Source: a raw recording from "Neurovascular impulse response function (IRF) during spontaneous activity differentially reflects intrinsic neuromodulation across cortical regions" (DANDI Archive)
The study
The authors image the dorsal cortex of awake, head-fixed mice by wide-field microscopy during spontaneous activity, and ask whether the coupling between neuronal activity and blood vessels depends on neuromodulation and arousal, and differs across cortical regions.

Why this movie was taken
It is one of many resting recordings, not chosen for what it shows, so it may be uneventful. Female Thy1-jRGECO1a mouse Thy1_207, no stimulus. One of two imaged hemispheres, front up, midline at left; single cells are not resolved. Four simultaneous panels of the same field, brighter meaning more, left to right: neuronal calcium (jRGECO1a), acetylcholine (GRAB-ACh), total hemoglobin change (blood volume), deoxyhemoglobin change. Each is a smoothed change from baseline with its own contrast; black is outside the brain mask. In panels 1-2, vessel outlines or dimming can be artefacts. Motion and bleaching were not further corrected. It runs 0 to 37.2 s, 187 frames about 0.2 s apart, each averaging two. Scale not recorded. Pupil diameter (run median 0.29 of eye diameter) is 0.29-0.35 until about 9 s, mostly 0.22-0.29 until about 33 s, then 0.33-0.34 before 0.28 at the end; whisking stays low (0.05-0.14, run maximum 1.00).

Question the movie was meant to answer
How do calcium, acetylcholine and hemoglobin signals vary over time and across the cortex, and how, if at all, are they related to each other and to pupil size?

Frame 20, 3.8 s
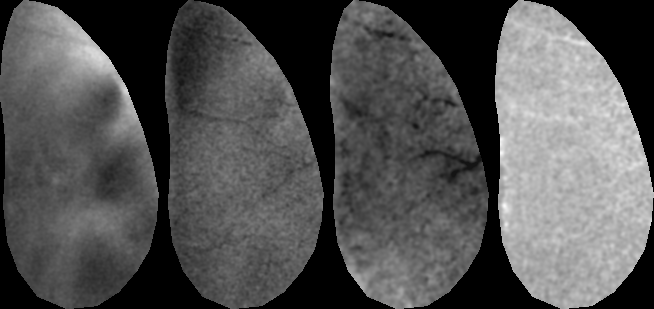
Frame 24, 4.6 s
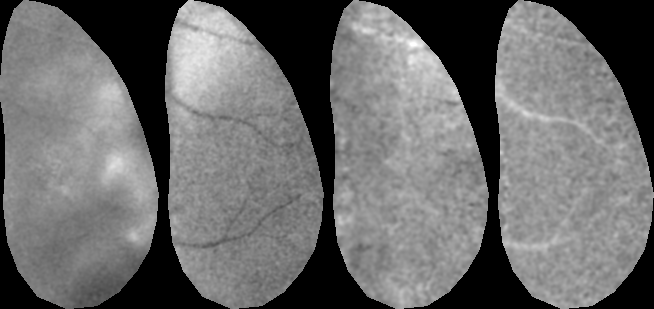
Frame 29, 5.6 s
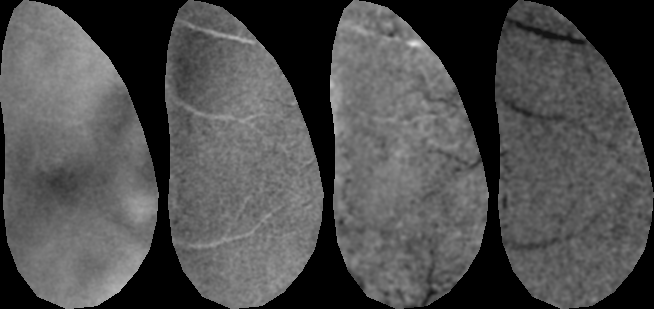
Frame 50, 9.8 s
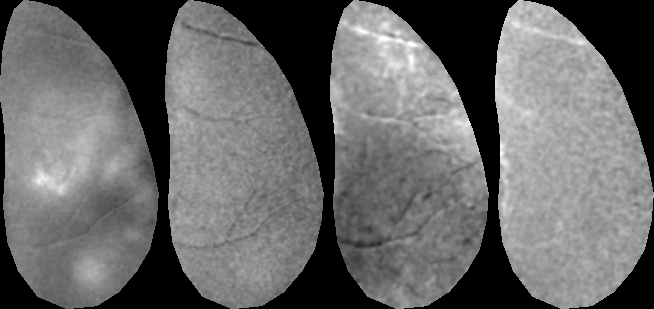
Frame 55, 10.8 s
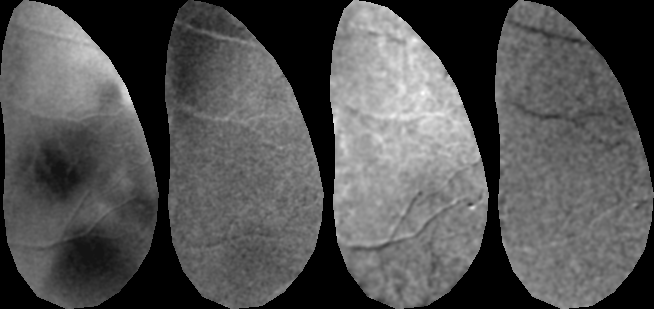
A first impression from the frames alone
Many acetylcholine pulses start in or just after a blood-volume trough, so the rise that follows may not be their effect. Seen: pulses near 4.0, 6.2, 11.6, 18.0-18.6, 23.8, 25.8 and 36.6 s begin when volume is low or just turning up, and refilling follows some of them. At 4.0 and 36.4 s the turn had already begun. Simple absorption does not explain this: acetylcholine was also at its lowest at 25.4 and 36.0 s, when volume was very low. The pulses near 1.2, 14.8 and 28.6 s came with high or rising volume and are exceptions. Inference: release and the vascular cycle may share a clock such as arousal, breathing or noradrenaline. The mean volume rise after pulses could then be a rebound from troughs rather than cholinergic dilation.

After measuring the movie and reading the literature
Acetylcholine pulses often start during blood-volume dips
In one 37-second mouse recording, 11 of 13 acetylcholine pulses began when cortical blood volume was below average; most of this can be predicted from the brain's own earlier acetylcholine activity, and the pattern was weak in a second movie of that mouse and absent in two other mice.

In this low-whisking mouse, cortical acetylcholine (ACh) came as sharp anteromedial pulses about 2.8 s apart, alongside calcium events, while blood volume (HbT) rose and fell across the hemisphere. The first reader noticed that many pulses begin when volume is low. That is correct: 11 of 13 objectively detected onsets fell below mean volume, averaging -0.52 SD. It holds in both halves of the clip and after single-frame dips are filtered out, though only 5 of 12 onsets lie below -0.5 SD once slow drift is removed.

What causes it is untested: there is no manipulation, noradrenaline or respiration record. Statistically, volume need not steer release. HbT peaks 0.4 s after ACh and dips near 1.8 s, so closely spaced events tend to start in the previous event's undershoot. ACh at least 0.6 s old, cross-validated, predicts -0.41 of -0.51 SD; restricting to at least 1.0 s old, only -0.21, with a borderline residual. Present ACh alone also predicts the low volume, because onsets are chosen at ACh minima and low ACh goes with low volume; models that include it therefore cannot prove the undershoot. Onset times alone and a borrowed, shrunken kernel fall short. Past HbT adds no information about coming ACh rises, in a test that finds 87% of simulated trough-triggered pulses. I hold the undershoot-plus-selection account at about 60%, for this movie only.

The proposed refuter was run. Across six movies, troughs with a pulse rise faster over 1 s than troughs matched for depth and descent (28 of 56 troughs, beta 0.64 SD, p about 0.003). The gain is gone by 1.6 s, shrinks with calcium included, and is not significant for a tight window or within this mouse. So refilling occurs without pulses, but is faster with them; this does not show that ACh dilates vessels. The shared-clock reading lacks positive support but is not excluded.

The pattern does not generalise: 8 of 13 onsets low in the same mouse's second movie, 4 of 12 and 5 of 11 in two other mice, untestable in two. The ACh kernel itself predicts HbT poorly outside this mouse. Small movements may deepen some troughs, and 5 Hz frames alias breathing.

The source record stresses noradrenaline and does not mention this; its paper was not accessible. PMC11177117, the nearest paper opened, has matching sensors, high calcium-ACh correlation and a post-stimulus undershoot. I score this as a real but probably ordinary consequence of repeated coupled events.

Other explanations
1) Shared arousal/noradrenaline or breathing clock, the later rise being rebound (first reader): about 20%. For: residuals in (b), (d), (e); pulse-free troughs also refill, and by 1.6 s equally (beta 0.12, p=0.37). Against: no positive evidence in this movie that HbT leads ACh, though that test was validated for trough-triggering, not for a common clock. The first reader's refuter is partly met: troughs with a pulse within 0.6 s rise faster over 1 s than troughs matched for depth and descent (beta 0.64 SD, p about 0.003, 28 of 56 troughs, 6 movies; without main 0.65, p=0.009; three other mice 0.54, p=0.018). It shrinks with calcium included (0.46, p=0.010), is not significant at +/-0.4 s (0.22-0.24, p 0.085-0.14; with calcium p 0.25-0.33) or within this mouse (0.59, p=0.056; 0.10, p=0.34). Main has only 2 pulse-free troughs of 12, so it cannot decide.
2) Movement at onset giving false HbT dips: about 8% as main cause, likely contributor at 6.0 and 11.6 s. In rec_16123982 HbT falls 0.27-0.41 uM (relative to the 0.8 s before onset) by 0.2 s after onset, suspiciously fast. Against: survives the median filter.
3) Hemoglobin or calcium crosstalk in the ACh panel: about 5%. ACh rises with rising HbT, the wrong sign for uncorrected absorption; over-correction predicts zero lag and a hemisphere-wide pattern, but ACh pulses are about 2x larger anteromedially. jRGECO1a gives 3-9% of the 470 nm channel (PMC11177117).
4) Chance or a quirk of this mouse or state: about 7%. Main p values are low, but no other testable mouse repeats it.

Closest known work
Nearest opened: PMC11177117, wide-field jRGECO1a + GRAB-ACh3.0 + HbO/HbR in awake mice. The Fig. 2(b) caption says it plots spontaneous calcium, ACh and Hb traces from secondary motor cortex, so it may show such pairs; the text reports high calcium-ACh correlation and, for air puffs, a hemodynamic peak with poststimulus undershoot. Same: sensors, area, undershoot. Left as new: only the volume phase at spontaneous ACh onsets, in one movie.
PMC13543906 (opened): periarteriolar cholinergic axon calcium precedes arteriole dilation by about 2.2 s on pinch under urethane; magnitude relation during stimulation but not at unstimulated baseline. Differs: anaesthetised, evoked, axons.
PMC3681769 (abstract only): basal-forebrain stimulation gives an atropine-sensitive biphasic flow response. Differs: evoked.
PMC4922613 (abstract only): global vascular fluctuations separable from local ones in awake mouse cortex; no ACh in the abstract.
PMC8802326 (abstract only): fidgeting drives spontaneous neural and hemodynamic signals (rival 2).
PMC10238096 (abstract only): cholinergic and noradrenergic axons share a behavioural-state signal; no blood volume in the abstract.

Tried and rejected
Volume before onset (-0.8 to -0.2 s) is less low than at onset: main -0.20 SD, p=0.025; rec_16123982 -0.28, p=0.067. Calcium as predictor instead of ACh: main cv r 0.60 vs 0.76, rec_16123982 -0.30, so calcium alone does not carry the explanation there. Adding calcium to ACh does not help in main (0.74). Residual tests including present ACh were dropped as evidence for the undershoot because present plus future ACh passes too. In rec_16123995 past HbT did improve ACh prediction (dR2 0.083, p below the shift-null resolution), but onsets there sat at high volume. Longer gaps did not clearly go with shallower troughs in main; in rec_16123982 longer gaps went with lower volume, against a fading undershoot.

